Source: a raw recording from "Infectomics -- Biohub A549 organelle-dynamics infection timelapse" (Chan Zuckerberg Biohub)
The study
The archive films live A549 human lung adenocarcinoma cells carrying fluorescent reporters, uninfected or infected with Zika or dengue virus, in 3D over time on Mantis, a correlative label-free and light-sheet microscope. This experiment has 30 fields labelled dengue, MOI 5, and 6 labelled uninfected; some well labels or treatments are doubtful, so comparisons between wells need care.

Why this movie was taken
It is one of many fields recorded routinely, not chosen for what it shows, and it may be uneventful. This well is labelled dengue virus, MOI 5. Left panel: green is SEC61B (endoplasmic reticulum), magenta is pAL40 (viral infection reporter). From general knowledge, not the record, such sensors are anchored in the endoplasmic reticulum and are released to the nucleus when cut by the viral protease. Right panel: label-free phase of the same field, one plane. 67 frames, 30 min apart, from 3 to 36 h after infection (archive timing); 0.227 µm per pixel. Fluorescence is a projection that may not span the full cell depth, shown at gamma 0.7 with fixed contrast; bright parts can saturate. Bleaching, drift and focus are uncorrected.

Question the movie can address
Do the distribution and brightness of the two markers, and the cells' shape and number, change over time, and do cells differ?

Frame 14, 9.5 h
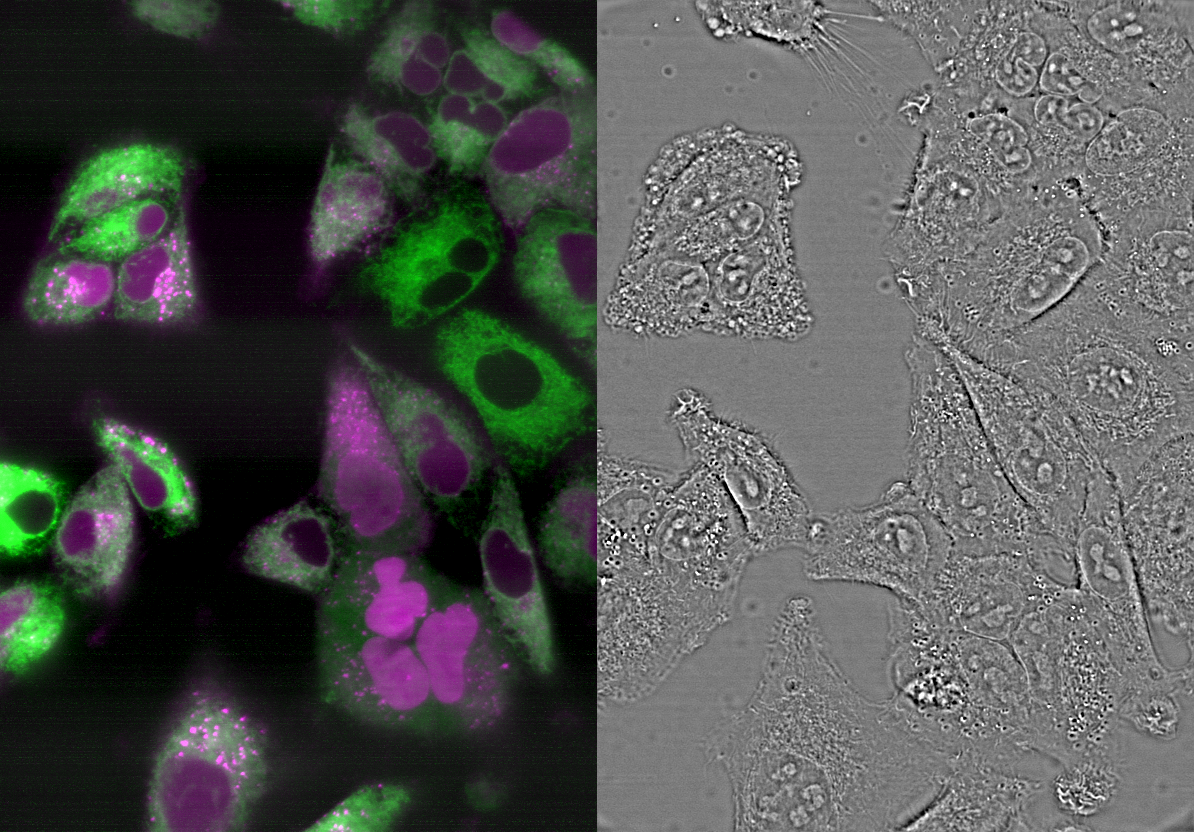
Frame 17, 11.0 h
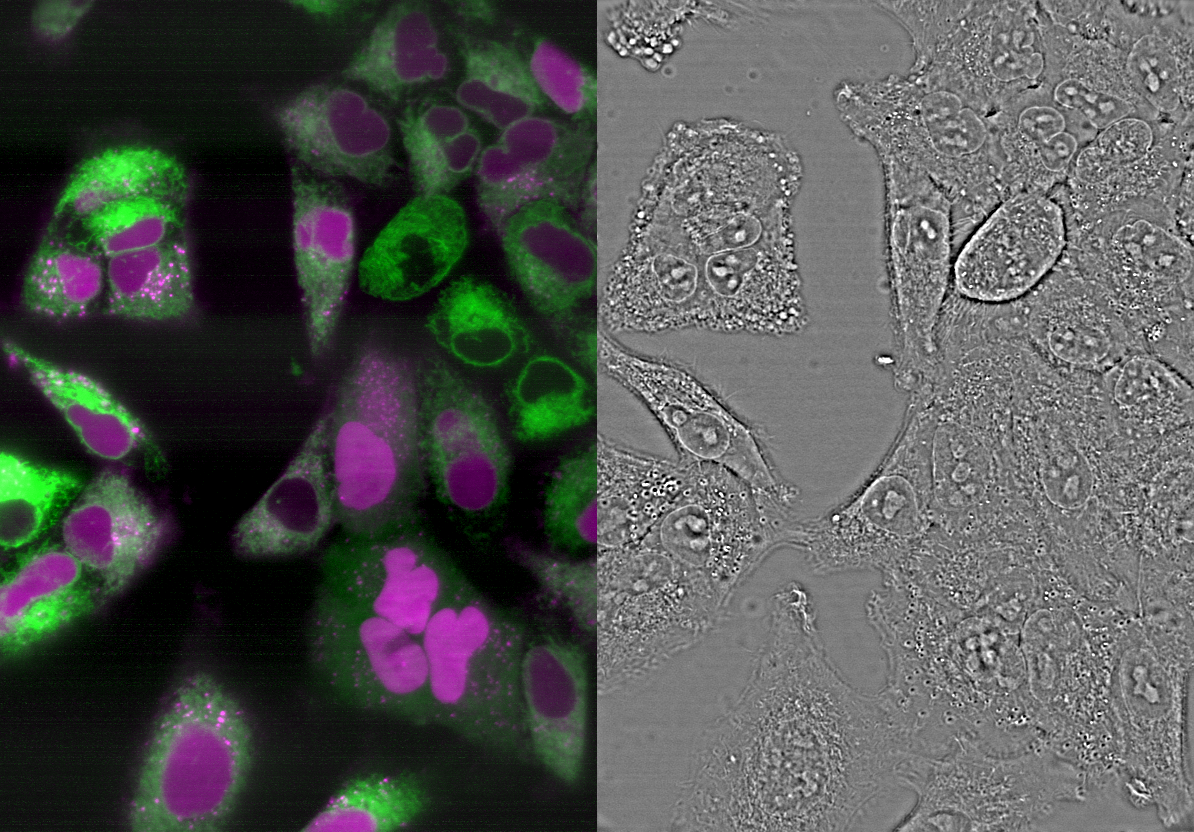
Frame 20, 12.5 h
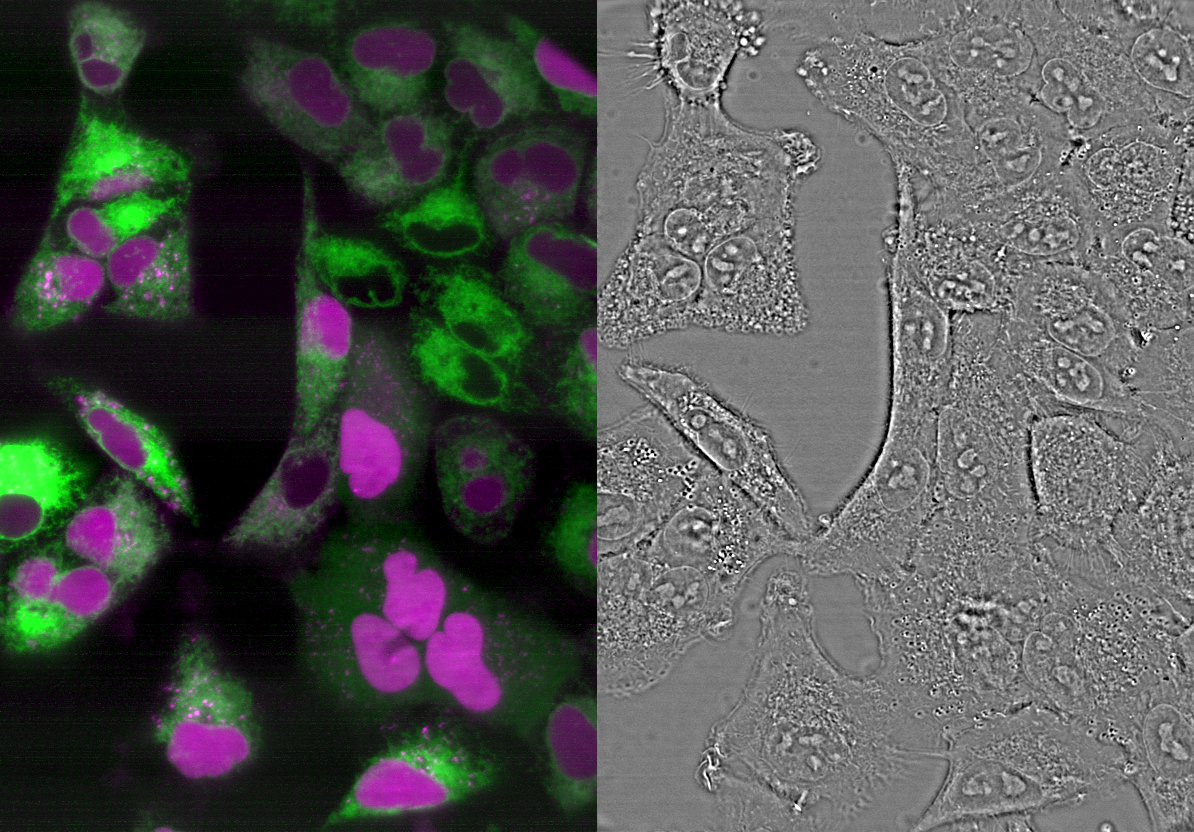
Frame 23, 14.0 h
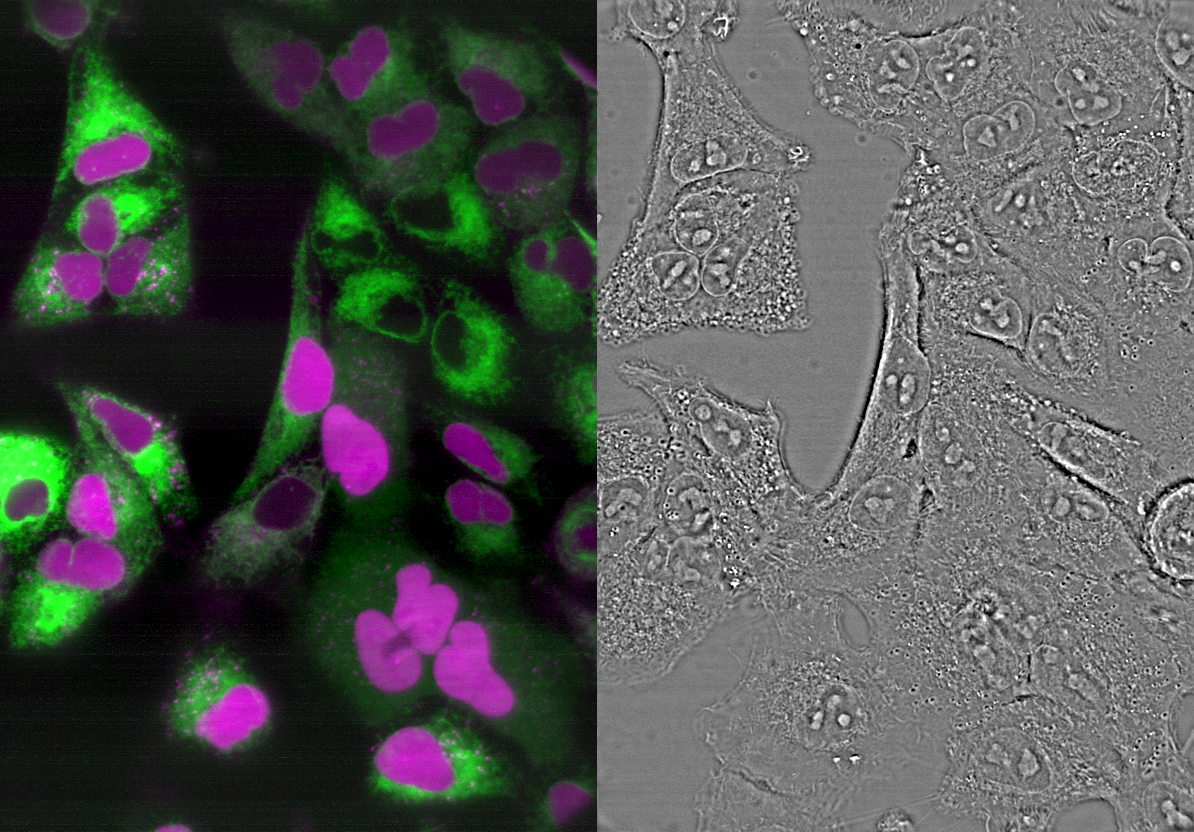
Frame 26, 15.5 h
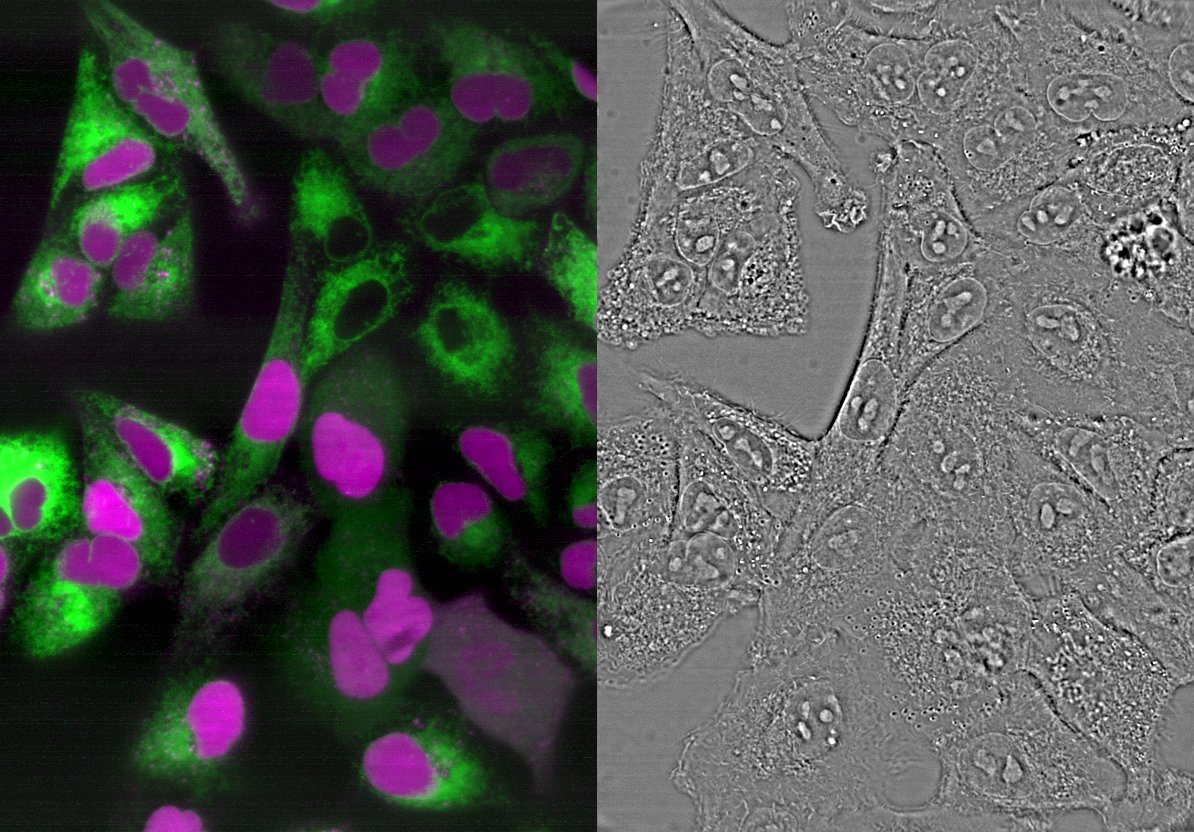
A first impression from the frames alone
Synchronous releasers, and later sisters, meet divergent fates. Seen: of three cells that release together at about 9 h, one divides at 16-16.5 h, one at 23.5-24 h, and one never divides and collapses by 31.5 h. In each dividing branch one daughter dies late (about 34-36 h) while its sister survives. Inference: time since release alone does not set fate. Unequal inheritance of replication membranes or survival factors, cell-cycle phase at infection, or chance could decide it.

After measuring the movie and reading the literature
Three infected neighbours diverge; sister fates stay unresolved
Three touching cells whose dengue sensor switched on within about an hour went on to divide early, divide late, or collapse with no division seen, but only 1 of 7 followed sister pairs clearly split into one collapsing and one intact cell, and that happened in the last hour of filming.

The claim that sisters meet opposite fates could not be tested properly: it needs many sister pairs, a longer film and markers of virus and cell death, none available. The one check possible, random placement, gave it no support. What stands is smaller.

Three touching cells with strong reporter and weak SEC61B signal move reporter to the nucleus within about an hour, at 8-9 h. All 3 of 3 then differ. The right cell divides at 15.5-16.5 h, the upper at 23.5-24 h, and the left, never seen to divide, retracts and blebs at 31.5 h. Fluorescence and phase agree.

Of the two claimed daughter deaths, one is clear. The right cell's outer daughter rounds at 35.5 h and blebs at 36 h. The film ends there, so its sister's survival was watched for half an hour. In the upper branch, one daughter contracts at 34 h, swells a vacuole and spills nuclear reporter, but by 35 h it again has a reporter-positive nucleus and stays attached. Its fate is unknown.

Across this movie and D4, 7 divisions after release had both daughters followed. One of 7 pairs is definitely discordant, 2 of 7 have one contracted, unresolved sister, and 4 of 7 have both cells present. Three events placed at random would fall in three different pairs 77% of the time. D2, C3, C2 and C4 show no clear release in sampled frames; C3, C2 and C4 also lose cells without it, so the collapses need not be viral.

The right cell's daughters had equal mean nuclear reporter after division (0.487 and 0.483) but 0.448 and 0.145 before collapse. The cell that collapsed began with more summed signal (1303 against 1048). Against any rule, the damaged upper daughter began brighter than its sister (0.496 against 0.345), the intact inner sister also dimmed late, and other nuclei dim without collapse. Partial projection, banding and bleaching could account for some dimming, but not for rounding and blebbing seen in phase.

I read this as ordinary variation in division and collapse times, cut off at 36 h. Cause and mechanism are untested. The archive record reports no such analysis. The nearest opened study, A549 pedigrees under a toxin, found that sisters tend to die alike (PMC6039982); a related dengue reporter was followed in single cells (PMC9640912). What is left as new is an anecdote from one cluster.

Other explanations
1. Unequal inheritance of replication membranes or survival factors (about 10%). For: reporter divergence in 1 pair. Against: mean nuclear reporter was equal after that division and the summed signal was higher in the cell that collapsed; in the upper branch the initially brighter daughter was the damaged one. Reporter is not a measure of replication membranes, so this is untested rather than excluded.
2. Cell-cycle phase at infection: would naturally give different division times; no cycle marker, untested, compatible with the favoured reading.
3. Local position, crowding or light dose: untested.
4. Collapse not due to virus: row C fields lose cells without release, but may carry an unrecorded treatment.
5. Mis-tracking: unlikely for the trio (<5%); both divisions seen in fluorescence and phase.
6. Imaging: the projection may miss part of the cell depth, and light-sheet bands and bleaching are uncorrected, so part of the dimming, and part of the signal loss in the contracting daughter, could be optical. It could not produce the divisions or the rounding and blebbing, which phase shows independently.

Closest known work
Nearest opened: PMC6039982 (searched passages), A549 pedigrees under yessotoxin. Same: cell line, lineage tracking, wide variation. Differs: a toxin, not a virus; many pedigrees, and sisters tend to die by the same modality.
PMC9640912 (opened, searched passages): ER-anchored dengue protease reporter. Same: release to the nucleus from about 8 h, measured in single cells. Differs: U2OS, 20 h film; no sister or death analysis in the passages retrieved.
Not opened, abstracts only: PMC6303304 (division and apoptosis timing with sister correlations under a drug); PMC6848270 and PMC4461398 (variable killing by TRAIL); PMC5676043 (cell-to-cell variation in HSV-1 infection).
Left as new: only an anecdote, lineages after sensor release in dengue-labelled A549 cells. My few searches found no sister-fate study in dengue, which does not show that none exists.

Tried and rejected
Pre-release traces followed puncta and were not used for exact onset. Segmented values for the damaged daughter at frames 63 and 66 were discarded because tracking jumped to a neighbour nucleus; a fixed window and images replaced them. The right-edge division at frames 40-42 was excluded because only one daughter stays in view. A D4 bottom division was excluded because one daughter leaves the field; its other daughter rounds and is lost at about frames 54-60, so excluding it lowers the collapse count. Nuclear dimming as a predictor of collapse was rejected because cells dim without collapsing and a brighter sister was damaged. Reporter spill at mitosis was not counted as death.

